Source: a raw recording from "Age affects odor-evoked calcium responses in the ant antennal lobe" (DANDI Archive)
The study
The authors image calcium in the antennal lobe of living clonal raider ants (Ooceraea biroi) to ask whether odour coding differs between young, nurse-like ants (about two weeks old) and older, forager-like ants (about two months old). Ants were given five general odorants, two alarm pheromones, or the paraffin oil solvent.

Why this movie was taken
It is one of many recordings in the collection, a solvent control in an 18-day-old worker imaged on a day when odours were used at 48%. GCaMP6s (brighter when calcium rises) is in Orco-positive olfactory sensory neurons, whose axons end in the glomeruli. Right antennal lobe; up is lateral, right is anterior, though the picture may be rotated or mirrored. Two-photon volumes, 1.21 s apart, 40 frames, 0 to 47.18 s; paraffin oil triggered from 2.4 to 7.4 s. Top row: mean of 4 planes 25-70 µm deep; bottom row: 4 planes 85-130 µm deep, each row with its own contrast. Left: fluorescence. Right: dF/F against the first 3 volumes (dark grey no change, brighter a rise, black a fall). Pixels 0.385 µm. Only 8 of 33 planes are used, so some glomeruli are missed. Planes are aligned in x and y only; depth shifts can give flicker or mottling, and bleaching slow dimming.

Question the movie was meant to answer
Does fluorescence in the glomeruli change when the solvent alone is given, and if so where and when?

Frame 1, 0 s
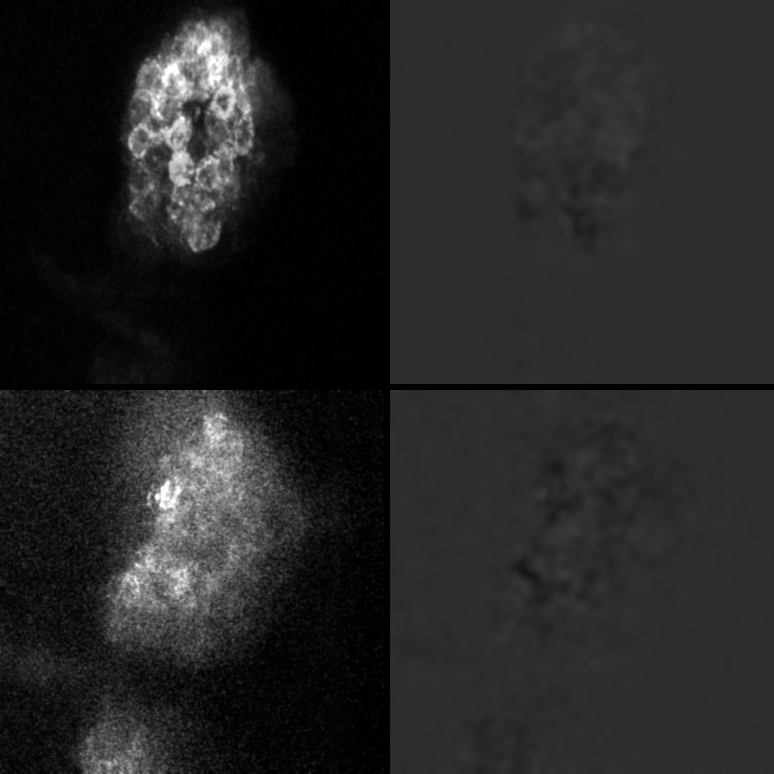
Olfactory sensory neurons in the ant's antenna send their axons into the antennal lobe, where they end in glomeruli, the compact synaptic units packed together here. In ants, as in other insects, neurons sharing a receptor generally converge on the same glomerulus, so an odour is represented by which glomeruli become active. Orco is the co-receptor that forms odour-gated channels with the tuned receptors. When spikes reach the terminals, calcium enters, drives transmitter release onto projection and local neurons, and brightens GCaMP6s. Those partner neurons are unlabelled, so the movie reports sensory input only. The test is whether paraffin oil, with its airflow, recruits any input without an added odorant.

The system is now at rest, 2.4 s before the trigger. Resting calcium and indicator level together outline the superficial glomeruli, many as bright rims around dimmer centres, which suggests that labelled terminals crowd the periphery. They surround a darker central gap, probably neuropil or tracts with few Orco axons. Deeper glomeruli blur together through scattering, apart from a few brighter clusters; their brightness alone does not show activity. dF/F is nearly flat. Its faint dark patches fall within the baseline period itself, so they give no evidence of inhibition and more likely reflect small depth shifts or resting fluctuation.

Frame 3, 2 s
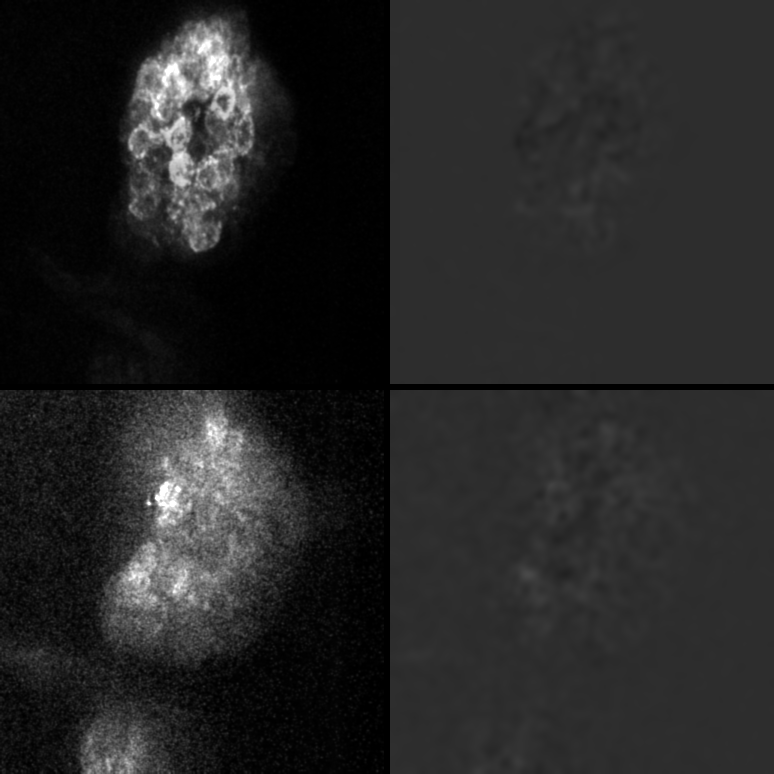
The sensory input remains at rest, with no glomerulus showing a calcium rise that stands out from baseline. This third volume falls almost exactly at the valve trigger, and vapour still has to reach the antenna, so little or no solvent-driven input is expected yet. The superficial glomeruli keep their rims and relative brightness, which suggests that resting calcium in the axon terminals is steady.

In the deeper lobe, the patch along its edge that looked dark at 0 s is now slightly bright. Terminals firing spontaneously could do this, but the bright clusters and the lobe's outline also change shape, so the tissue has more probably shifted slightly in depth, bringing different terminals into the sampled planes. Because this volume is itself one of the three that define the baseline, a low first value makes a later one look high. These faint changes therefore set the noise level that any solvent response must exceed.

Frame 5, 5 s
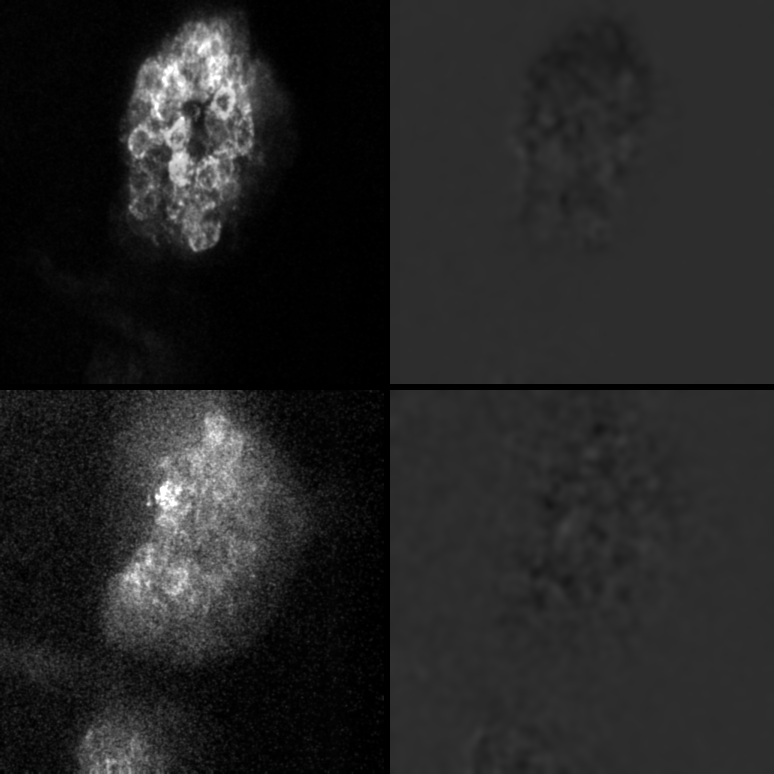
About 2.4 s into the trigger, paraffin oil has not visibly recruited any glomerulus. GCaMP6s has instead dimmed by about 3% across many superficial glomeruli, and by about 6% toward the end of the lobe that is probably lateral. At 4 s the rim of the glomerulus at the opposite end brightened faintly, but this was gone one volume later. Since GCaMP6s usually reports strong firing as a signal lasting seconds, that rim brightening probably reflects tissue movement.

The broad fall could mean less calcium in the terminals, either because the solvent or airflow suppresses spontaneous firing or because GABAergic local neurons inhibit the terminals presynaptically. In the honeybee antennal lobe, clean air excites some glomeruli and inhibits others [PMC8691435]. Here the fall spreads across neighbouring glomeruli instead of following their borders, which fits a slight shift in depth as well. Bleaching alone fits poorly, because the mean was flat through 4 s and then dropped within one volume, at about the time a stimulus should arrive. The superficial outlines have barely changed, so neither suppression nor movement is yet favoured; a fall that persists or tracks the stimulus would make suppression more plausible.

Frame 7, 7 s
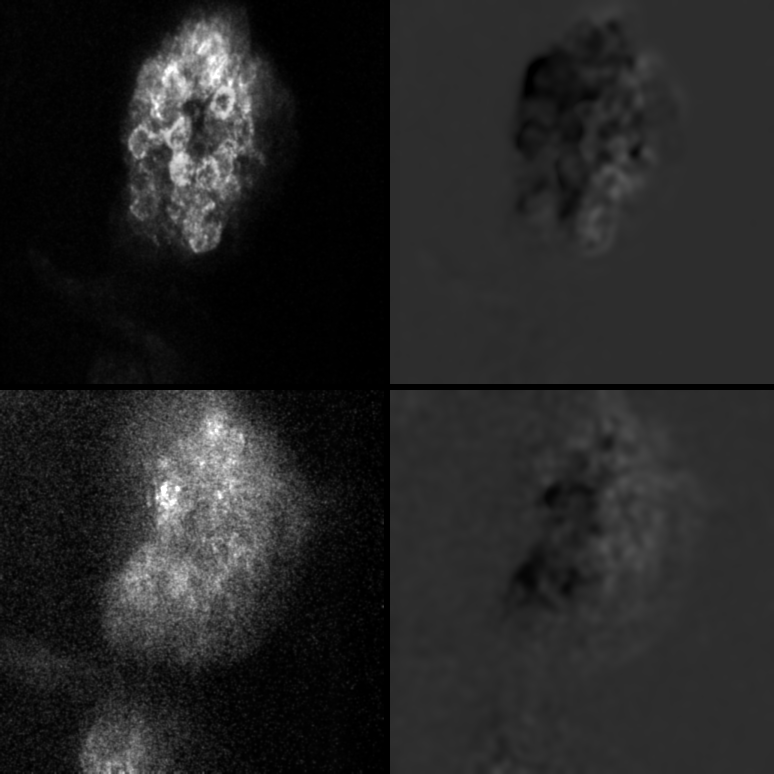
The brain has most likely shifted or tilted, and no solvent-evoked pattern of glomerular input can be separated from that movement. The mild dimming only deepened slightly by 6 s. Within the next volume, near the end of the trigger, GCaMP6s signal fell sharply along one flank of the lobe and rose more weakly along the other, at both depths.

Receptor-specific input should brighten individual glomeruli, and presynaptic inhibition should dim terminals without rearranging them. Here the change crosses many glomeruli, while deep clusters on the falling flank blur and new bright points appear farther in, as if different terminals had entered the planes. Muscles of the antennae or pharynx may have pulled on the brain, perhaps by chance or as a reaction to the airflow or solvent.

The superficial glomeruli at the end opposite the probable lateral pole also brighten. Real input could be hidden there, and a rise that outlasts the displacement would support it.

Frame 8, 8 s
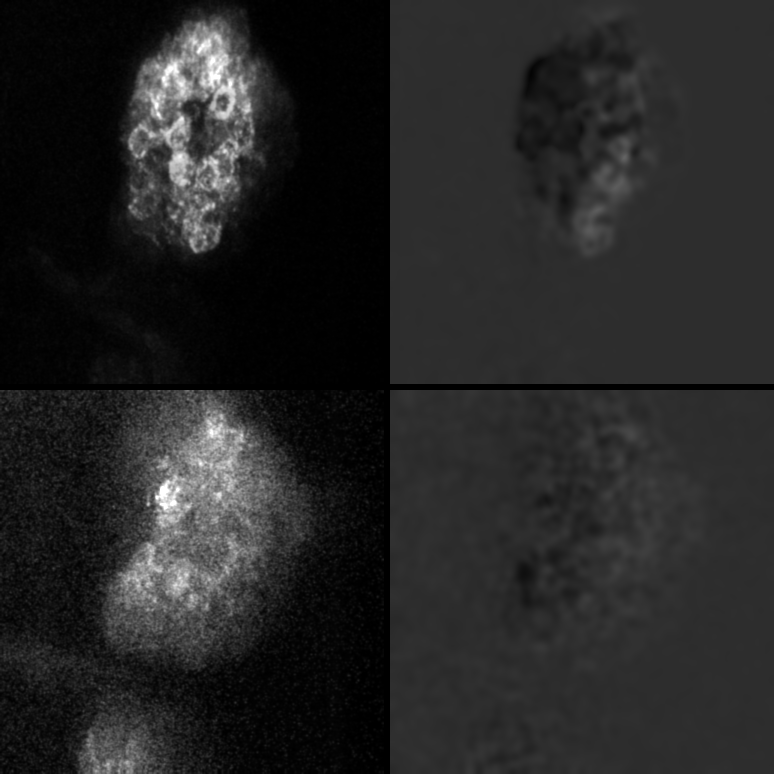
The deep lobe has moved roughly halfway back, about a second after the trigger ended. Its blurred clusters sharpen and a rim-like arrangement of terminals around a darker centre reappears. The fall on one deep flank and the rise on the other both weaken, though a dark spot and a diffuse rise remain. Recovery of structure as well as brightness, starting within one volume, supports brief brain displacement over inhibition.

The superficial glomeruli have not fully followed. The flank that dimmed is somewhat less dark but still about 12% below baseline, so the tissue is probably still tilted or offset in depth. Meanwhile, GCaMP6s in the group of glomeruli at the probable medial end brightens further, from about 10% to 15% above baseline, even as the deep disturbance subsides. This makes weak, delayed input from the solvent or airflow more plausible there, since GCaMP6s decays slowly. However, residual tilt would also pair a rise at this end with a fall on the opposite flank, so the rise becomes convincing only if it persists once that flank recovers.

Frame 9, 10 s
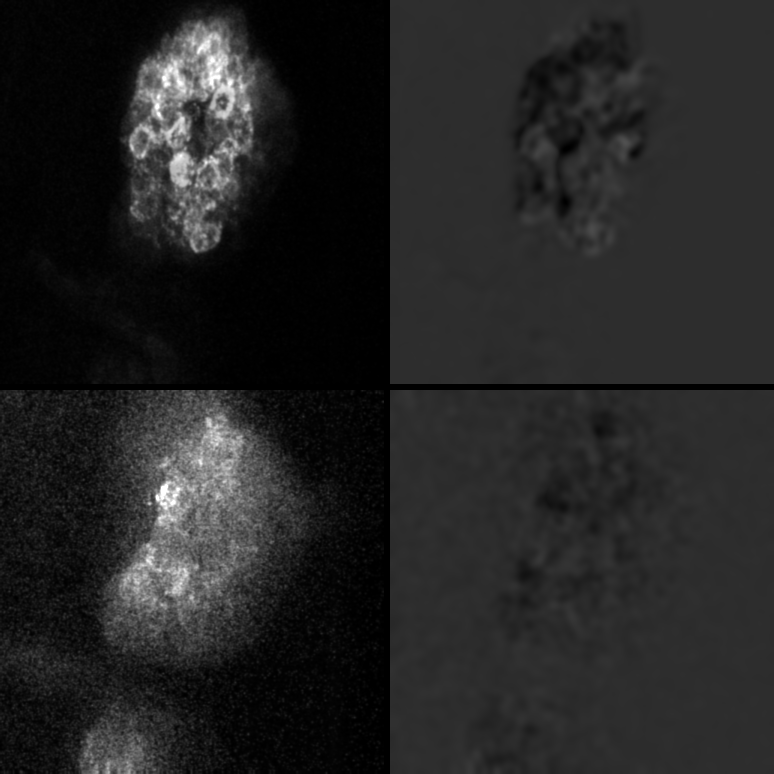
The raised signal at the probable medial end has mostly subsided, from about 15% to 3-6% above baseline within one volume, so it fails the persistence test set at 8 s. The opposite flank, however, has hardly recovered and remains about 11% below baseline. The rise and fall therefore did not fade together, and a simple return from tilt does not explain both. A brief, weak input to the medial glomeruli is not excluded, although in another recording from this ant the rise evoked by isopropanol took several seconds to halve. The brain may have relaxed in part while staying at a new depth, or calcium on the dimmed flank may have stayed low.

The superficial lobe has not settled. Its broad dark flank has broken into small dark and bright patches, some side by side along glomerular edges, as expected when terminal-rich rims sit slightly out of place. The probable lateral pole has also darkened again, so some depth offset remains. The deep glomeruli are near baseline apart from weak dark mottling, with no local calcium rise about 2 s after the trigger ended.

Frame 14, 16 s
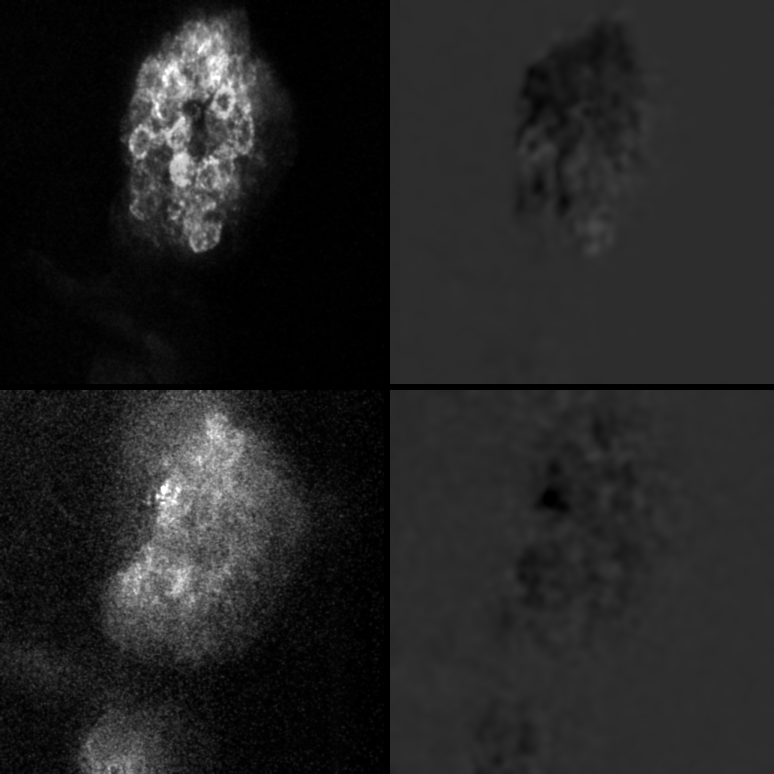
About 4 to 9 s after the trigger ended, the antennal lobe still shows no rise attributable to paraffin oil. The brain instead seems to keep moving. At 11 s the fine mottling of the superficial glomeruli softens, but the lobe stays about 5% below baseline and the dimmed flank about 9% below. Mottling then sharpens into a strong mosaic of rises and falls by 15 s, repeating the arrangement seen at 10 s, and disappears within one volume at 16 s. Calcium in many separate receptor channels would be unlikely to rise, fall and reset together this way, whereas terminal-rich rims shifting in and out of the planes would.

Smooth dimming remains at 16 s, especially toward the probable lateral pole. This fall has now outlasted the stimulus by several seconds, so it could be a lasting depth offset, bleaching or lower resting calcium. The endmost glomerulus at the probable medial end stays a steady few percent above baseline, so small sustained input remains possible there.

The brightest deep cluster, already slightly dim at 10 s, dims more steeply from 13 to 16 s. Its terminals could be firing less or receiving presynaptic inhibition, but weaker dimming nearby makes depth drift more likely.

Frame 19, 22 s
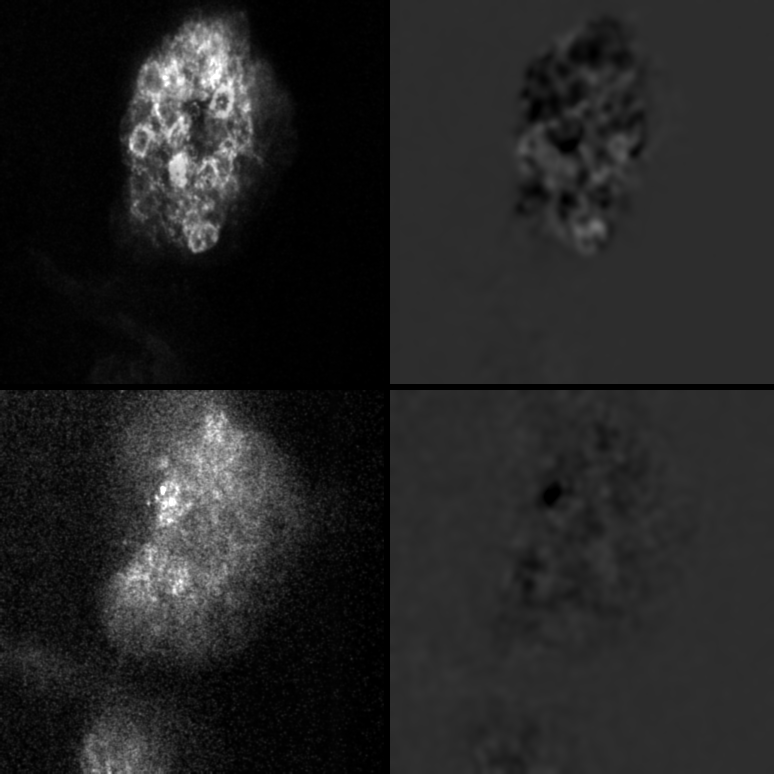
The antennal lobe has most likely shifted in depth again, now 13 to 15 s after the trigger ended, with no sign of a late solvent response. Through 19 s the superficial terminals keep the same smooth, mild dimming toward the probable lateral pole. Over the next two volumes, GCaMP6s then breaks into a coarse mosaic of rises and falls at the scale of glomeruli or smaller, arranged almost exactly as it was at 15 s. The tissue therefore probably returned to the same displaced position.

Separate receptor channels could rise and fall independently, but here their cross-sections change too. A ring-shaped glomerulus beside the central gap loses part of its rim where the strongest dark spot appears, and the bright, compact one below it narrows. The endmost glomerulus gains a sharp bright patch, but averaged over its area it rises only about 8%, half as much as at 8 s. Its internal pattern also changes more than at any earlier time, so a new slice through dense terminals explains it better than sustained firing.

In the deep lobe, the dimming of the bright cluster has stopped progressing and is confined to a small spot, while neighbouring terminals stay bright. This argues against spreading inhibition or simple bleaching.

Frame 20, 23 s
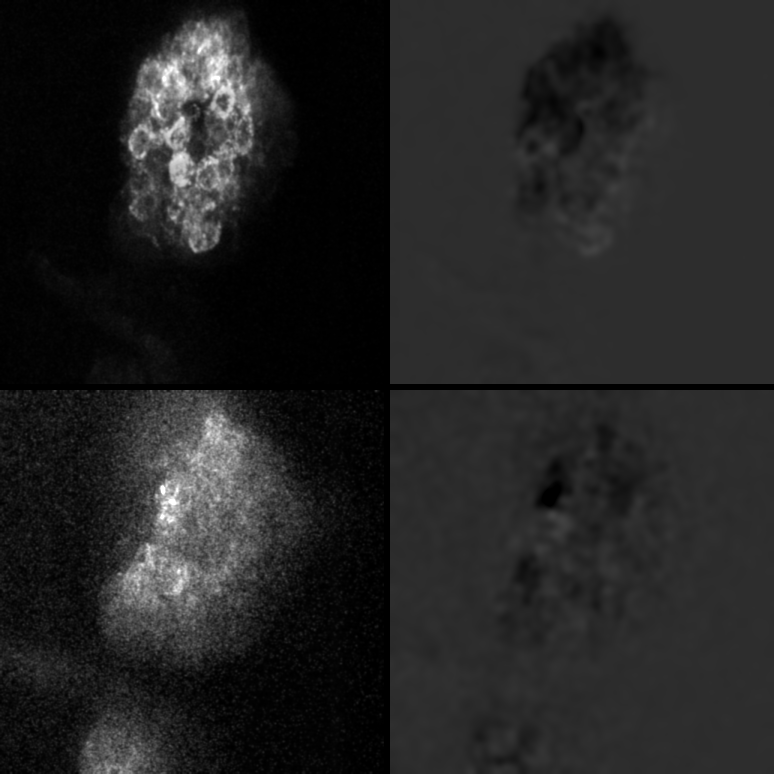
The superficial lobe has sprung back within one volume, which supports the view that the mosaic at 22 s was displaced tissue and not a set of receptor channels changing their firing. Rises and falls vanish together, and structure returns with them: the ring-shaped glomerulus beside the central gap regains a closed rim, and the compact one below it rounds out. Decay of GCaMP6s could explain fading rises, but not the simultaneous recovery of the dark patches and outlines. In the endmost glomerulus, only a faint crescent along the outer rim stays raised, as expected from a slightly misplaced edge.

What remains is the smooth dimming toward the probable lateral pole and along one flank, so a residual tilt or depth offset probably persists, perhaps with some bleaching. In the deep lobe, dimming of the bright cluster resumes after its pause: the dark spot lengthens and has a faint bright patch next to it, a pairing that suggests shifted terminals. About 16 s after the trigger, no solvent response is evident.

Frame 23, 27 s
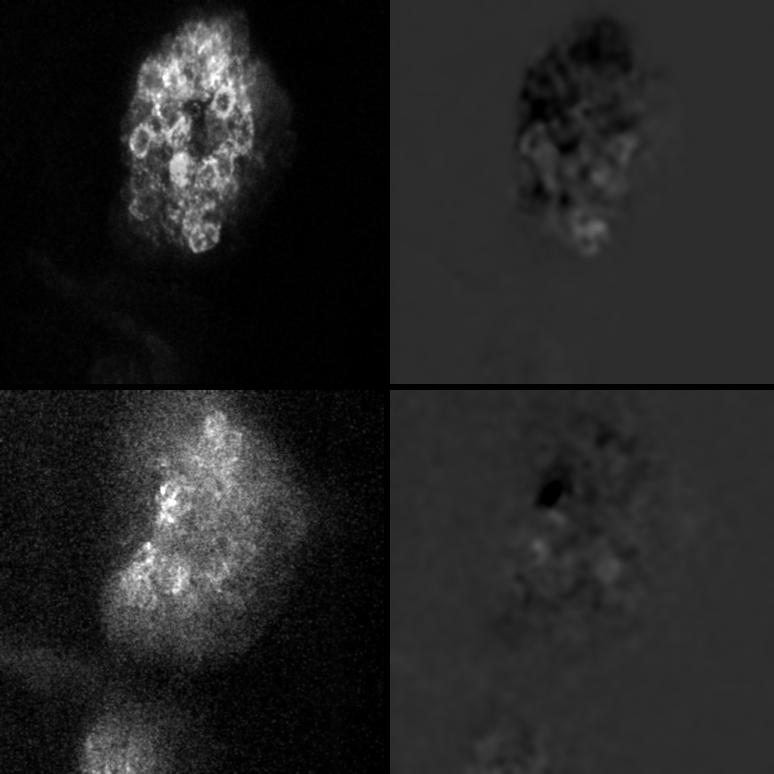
The brain has most likely moved again, about 19 s after the trigger ended, returning the superficial lobe to a mosaic like that at 22 s. The change builds in steps: the smooth dimming barely alters at 24 s, faint mottling and a brighter endmost glomerulus appear at 25 s, and sharp rises and falls cross much of the lobe by 27 s. A displacement that recurs long after the stimulus suggests spontaneous muscle or haemolymph movements, though neither is visible here.

The deep lobe supports this: terminals near the probable lateral pole resolve into small rings, and the lower clusters regain texture as weak rises appear among them. Bleaching or inhibition would not sharpen structure in this way.

The deep dark spot persists throughout, so it does not simply follow the superficial mosaic. A lasting local offset is likely, but lower calcium in those few terminals cannot be excluded. The endmost glomerulus again brightens with the mosaic, which weakens the case for sustained solvent input.

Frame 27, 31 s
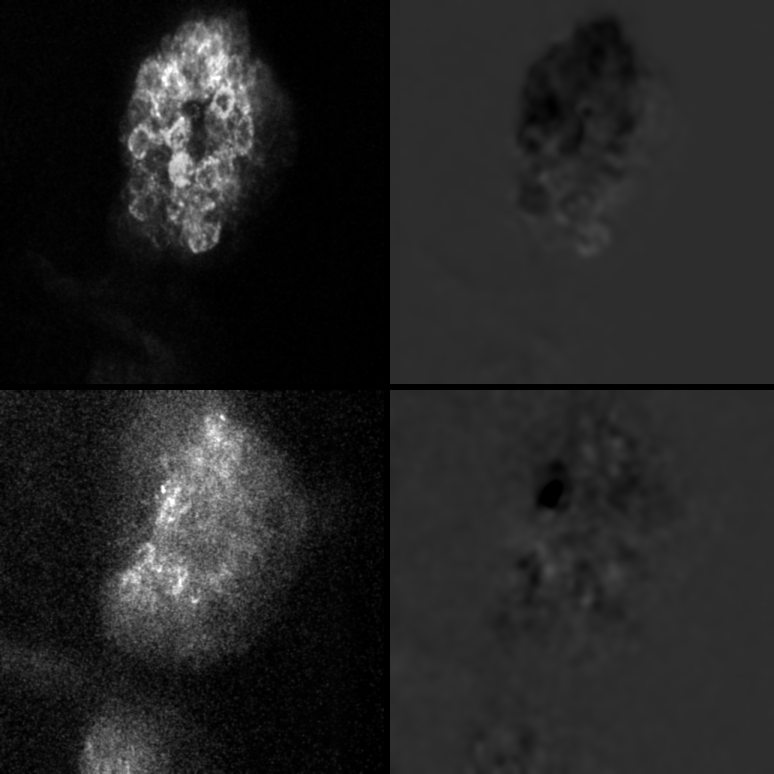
The superficial lobe has again relaxed within one volume. This is the third time, after 15 and 22 s, that a mosaic has appeared and vanished as a unit, so brief brain displacement remains the best explanation. By 28 s most sharp rises and falls have faded, and by 29 s only smooth dimming toward the probable lateral pole remains. That dimming then deepens a little and spreads along one flank through 31 s, while the endmost glomerulus falls back to a faint raised rim. Its rise has thus gone with the mosaic once more, unlike a lasting sensory input.

The deep lobe does not reset with it. Small bright points, probably axon terminals or swellings, appear beside the lower cluster at 28 s and at the probable lateral tip by 29 s, and both are still visible at 31 s while nearby clusters change shape. New terminals entering the sampled planes fit this better than a calcium transient, though local activity is possible. The upper deep cluster keeps losing signal and is now about a quarter below baseline. About 24 s after the trigger, no solvent response is evident.

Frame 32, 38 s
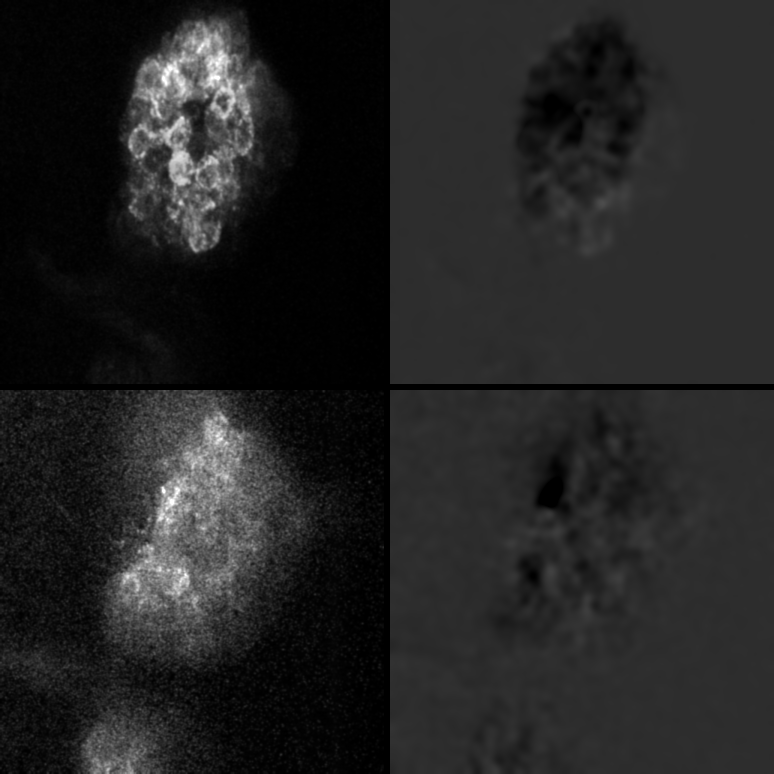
The superficial lobe has gone through a fourth brief displacement, with slower drift continuing beneath it. At 33 s GCaMP6s breaks into the familiar mosaic and the endmost glomerulus brightens in part; both changes fade by 34 s. The mosaics at 15, 22, 27 and 33 s come roughly 5 to 7 s apart, which suggests a loosely recurring body movement, perhaps pumping of haemolymph or gut muscle, although sampling every 1.2 s could disguise a faster rhythm.

The smooth dimming then deepens through 38 s and covers both flanks, while the probable medial end stays near or slightly above baseline. Depth drift or tilt, probably with some bleaching, fits this uneven loss; a slow fall in resting calcium is possible.

In the deep lobe, the lower cluster resolves into ring-like profiles as a second dark spot deepens there. The bright point beside it peaks with the 33 s mosaic and is gone by 36 s, as expected of a terminal passing through the planes. The upper cluster is now about 30% below baseline. About 30 s after the trigger, no solvent response is evident.

